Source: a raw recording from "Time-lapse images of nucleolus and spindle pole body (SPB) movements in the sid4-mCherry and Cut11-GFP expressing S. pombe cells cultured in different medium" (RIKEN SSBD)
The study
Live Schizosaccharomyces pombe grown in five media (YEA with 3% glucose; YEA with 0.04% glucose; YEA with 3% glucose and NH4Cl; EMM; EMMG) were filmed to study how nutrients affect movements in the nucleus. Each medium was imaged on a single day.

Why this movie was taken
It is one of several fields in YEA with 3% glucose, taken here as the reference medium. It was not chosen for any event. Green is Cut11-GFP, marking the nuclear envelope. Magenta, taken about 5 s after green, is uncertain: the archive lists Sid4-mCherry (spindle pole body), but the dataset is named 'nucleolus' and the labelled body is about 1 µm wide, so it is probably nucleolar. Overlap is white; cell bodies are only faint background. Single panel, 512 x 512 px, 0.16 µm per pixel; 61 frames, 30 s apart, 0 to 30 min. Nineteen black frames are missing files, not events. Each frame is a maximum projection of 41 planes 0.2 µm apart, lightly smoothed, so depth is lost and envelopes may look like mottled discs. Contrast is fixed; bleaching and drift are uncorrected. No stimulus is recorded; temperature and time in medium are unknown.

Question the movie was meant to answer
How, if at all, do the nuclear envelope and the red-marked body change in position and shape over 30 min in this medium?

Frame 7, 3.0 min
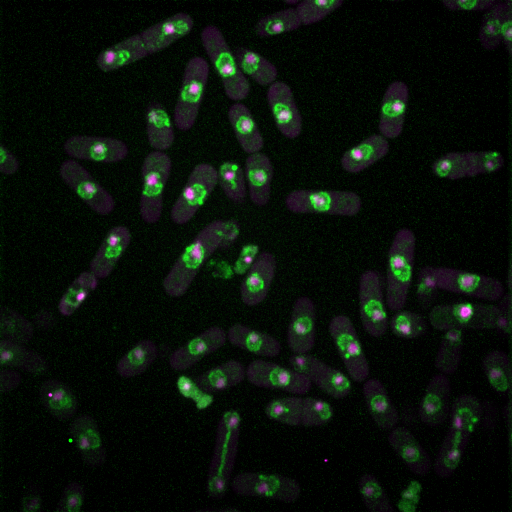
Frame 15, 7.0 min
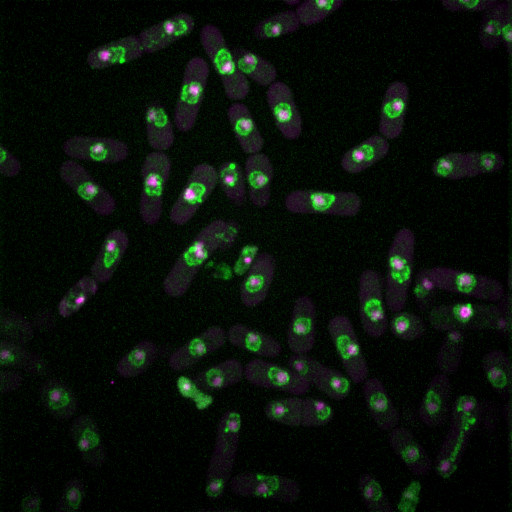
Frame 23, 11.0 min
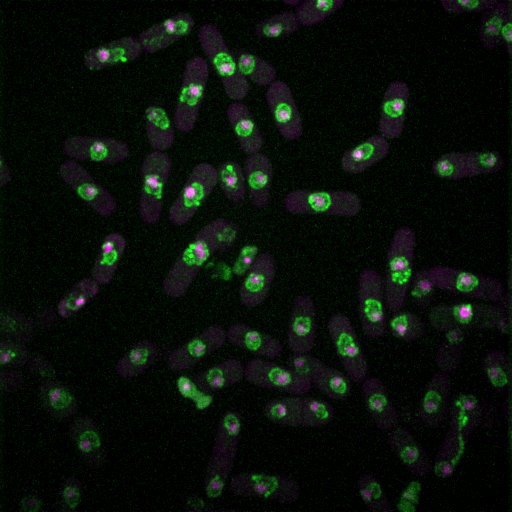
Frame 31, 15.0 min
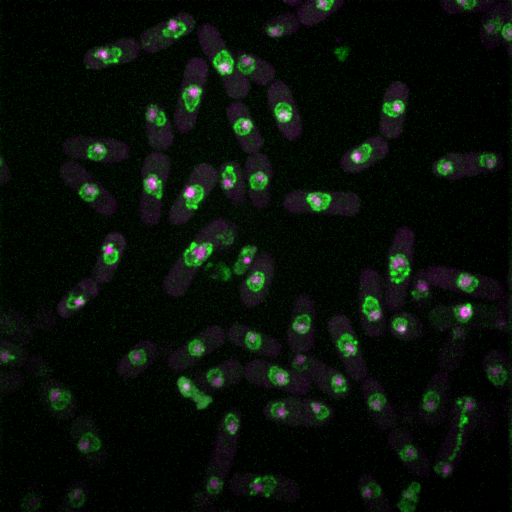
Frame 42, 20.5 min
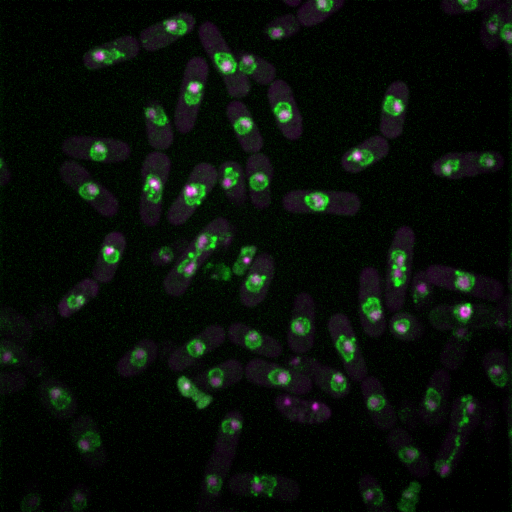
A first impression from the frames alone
A beaded nuclear bridge outlasts anaphase stall and septum appearance, while a smoother bridge clears before the septum. Seen and measured in the notes: the bridge stays until 22.5-24 min although the nuclei stall near 11 µm by about 11 min and a dark line, probably the septum, is visible from about 15.5 min. In the first division the thinner, more continuous bridge breaks by 6 min, before its septum is visible. Known: localised pore loss in the bridge normally precedes its opening and spindle disassembly. Inference: a bridge overloaded with clustered pores may be slow to clear, and the septum may then cut it. The three late divisions also make beaded bridges but the movie ends too early to see whether they persist.

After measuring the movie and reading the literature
One yeast nuclear bridge outlasts the dividing wall
In 1 of 6 dividing fission yeast cells that could be timed, the thin membrane bridge between the two new nuclei stayed intact for about 8 minutes after the dividing wall became visible, while in the other five it was lost before or at about the time the wall appeared.

The cause could not be tested: there is no tubulin, DNA, import or septum marker. What follows is one cell, counted against five others.

Fission yeast divides its nucleus inside the envelope. The nucleus becomes a dumbbell, and the thin bridge normally loses its pores and opens locally, which lets the spindle disassemble (established).

The observation is real. In the lower-right cell the bodies reach 11 um by 8 min and stay there to 22.5 min, with a bridge visible up to 20.5-21.5 min. A transverse dark line, almost certainly the septum, is measurable from 14.5-15.5 min. The bridge opens at that position about 22.5 min, and the nuclei then move back to 8.7 um, leaving bright stumps. The lower-left cell loses its bridge by 6 min, before its line at about 10.5 min, but it was already well into anaphase at frame 1, so raw lifetimes cannot be compared.

Under one rule, the bridge outlasts the line by about 8 min in 1 of 6 cells. In three it breaks 2-5.5 min earlier, and in two (N, Q) at about the same time. The contrast is therefore narrower than first stated: some ordinary cells lose the bridge just as the line appears. Aligned on 5 um separation, the break takes 19.5 min in this cell, 11 in N and about 7 in Q, while the line takes 11.5, 11 and about 7.5 min. The bridge is late and the septum is not early, though this rests on three cells. No clear repeat was found in five other movies.

The proposed cause does not hold well. Cell N has large clusters before anaphase yet clears promptly, and bridge signal relative to nuclei is not raised in B. Beading differs modestly (0.23 against 0.15-0.17) in the dimmest bridge. That the septum may cut the bridge fits place and time. Against it, the bridge was thinnest there before the line was visible, nuclear retraction is absent at N's break, and a maximum projection cannot show whether the septum ring was still open.

Overlap of septation with anaphase B is normal in wild type (PMC5993333), and delayed midregion opening is known from cold telomere entanglement and Imp1 loss (PMC11148042). What remains is a single long-lived bridge of unknown cause. The dataset has no paper, and its record does not mention bridges. To decide, image tubulin, an import reporter and a septum dye in many cells.

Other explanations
1. Clustered pores overload the bridge and slow its clearing (first reader): about 10%. Against: N carries large clusters before anaphase and clears about 5 min after elongation stops; bridge over nuclear signal is no higher in B (about 1.5-2.0) than in N (1.5-1.9) or A (1.6-2.0). C, D, E and H are beaded but censored at 30 min, so a relation is untested in them.
2. Normal long tail: septum ingression overlaps anaphase B in wild type anyway: about 30% as the whole account. For: N and Q already show break and line at about the same time, and only 3 uncensored lifetimes exist (B, N, Q). Against: an 8 min gap is well outside the other five.
Possible causes within the main reading, not separable here: entangled DNA delaying opening (red bodies separate cleanly, no DNA marker); light damage or poor health (B is bent, has unequal daughters and clusters).
3. Artefact: under 5% for persistence. A maximum projection can hide a gap, or lay a bridge over an incomplete septum ring, so 'bridge crosses septum' is seen only in projection; a ring still open in the middle is fully compatible and likely.

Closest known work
Nearest: PMC5993333 (opened). Wild-type septation starts early in anaphase B, 7.1-8.7 min before spindle disassembly; nuclei retract at telophase; in long cells spindle disassembly comes close to septum closure. Same: septum and anaphase overlap. Differs: septum dye and spindle, population means; not one outlying Cut11 bridge. Because the dye sees the septum earlier than a dark line does, overlap itself is not new.
PMC11148042 (opened): midregion envelope opening about 10 min after anaphase onset, delayed to about 12 min by telomere entanglement in cold taz1 deletion through Rif1; loss of Imp1 over-stabilises the midregion. Differs: mutant or cold, smaller delay; no septum outcome in the passages read.
PMC9018073 (opened): Cut11-mCherry bridge kymographs; reviews Dey 2020, Lucena 2015, Exposito-Serrano 2020; Cut11 clusters in nem1 deletion; spindles last up to 40 min if disassembly is delayed. No link of clusters to bridge lifetime in the passages read.
PMC6509349 (opened): rDNA bridges after histone H2A shortage, meiotic passages. PMC7619396 (opened): search words gave no relevant passage. 
Dey, Lucena and Exposito-Serrano were not found or opened.
Left as new: one unperturbed cell with a bridge persisting about 8 min past a visible line.

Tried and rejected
Free search for the largest red dip and automatic choice of septum site were unreliable: vacuoles or nuclear flanks were picked in B, M and F, and a check's rule did not find B's visible line. A check fixed the site from the kymographs (by eye) and did find it; its line times for M and Q are weak. Automatic break times for F and V (21.5 and 29 min) are wrong by eye; images and profiles were used. H tracking was unstable. C, D, E and H are censored. Field 9 cell O loses its bridge early but its septum could not be scored; EMM cell U was abnormal. Bridge-load test: no excess in B.

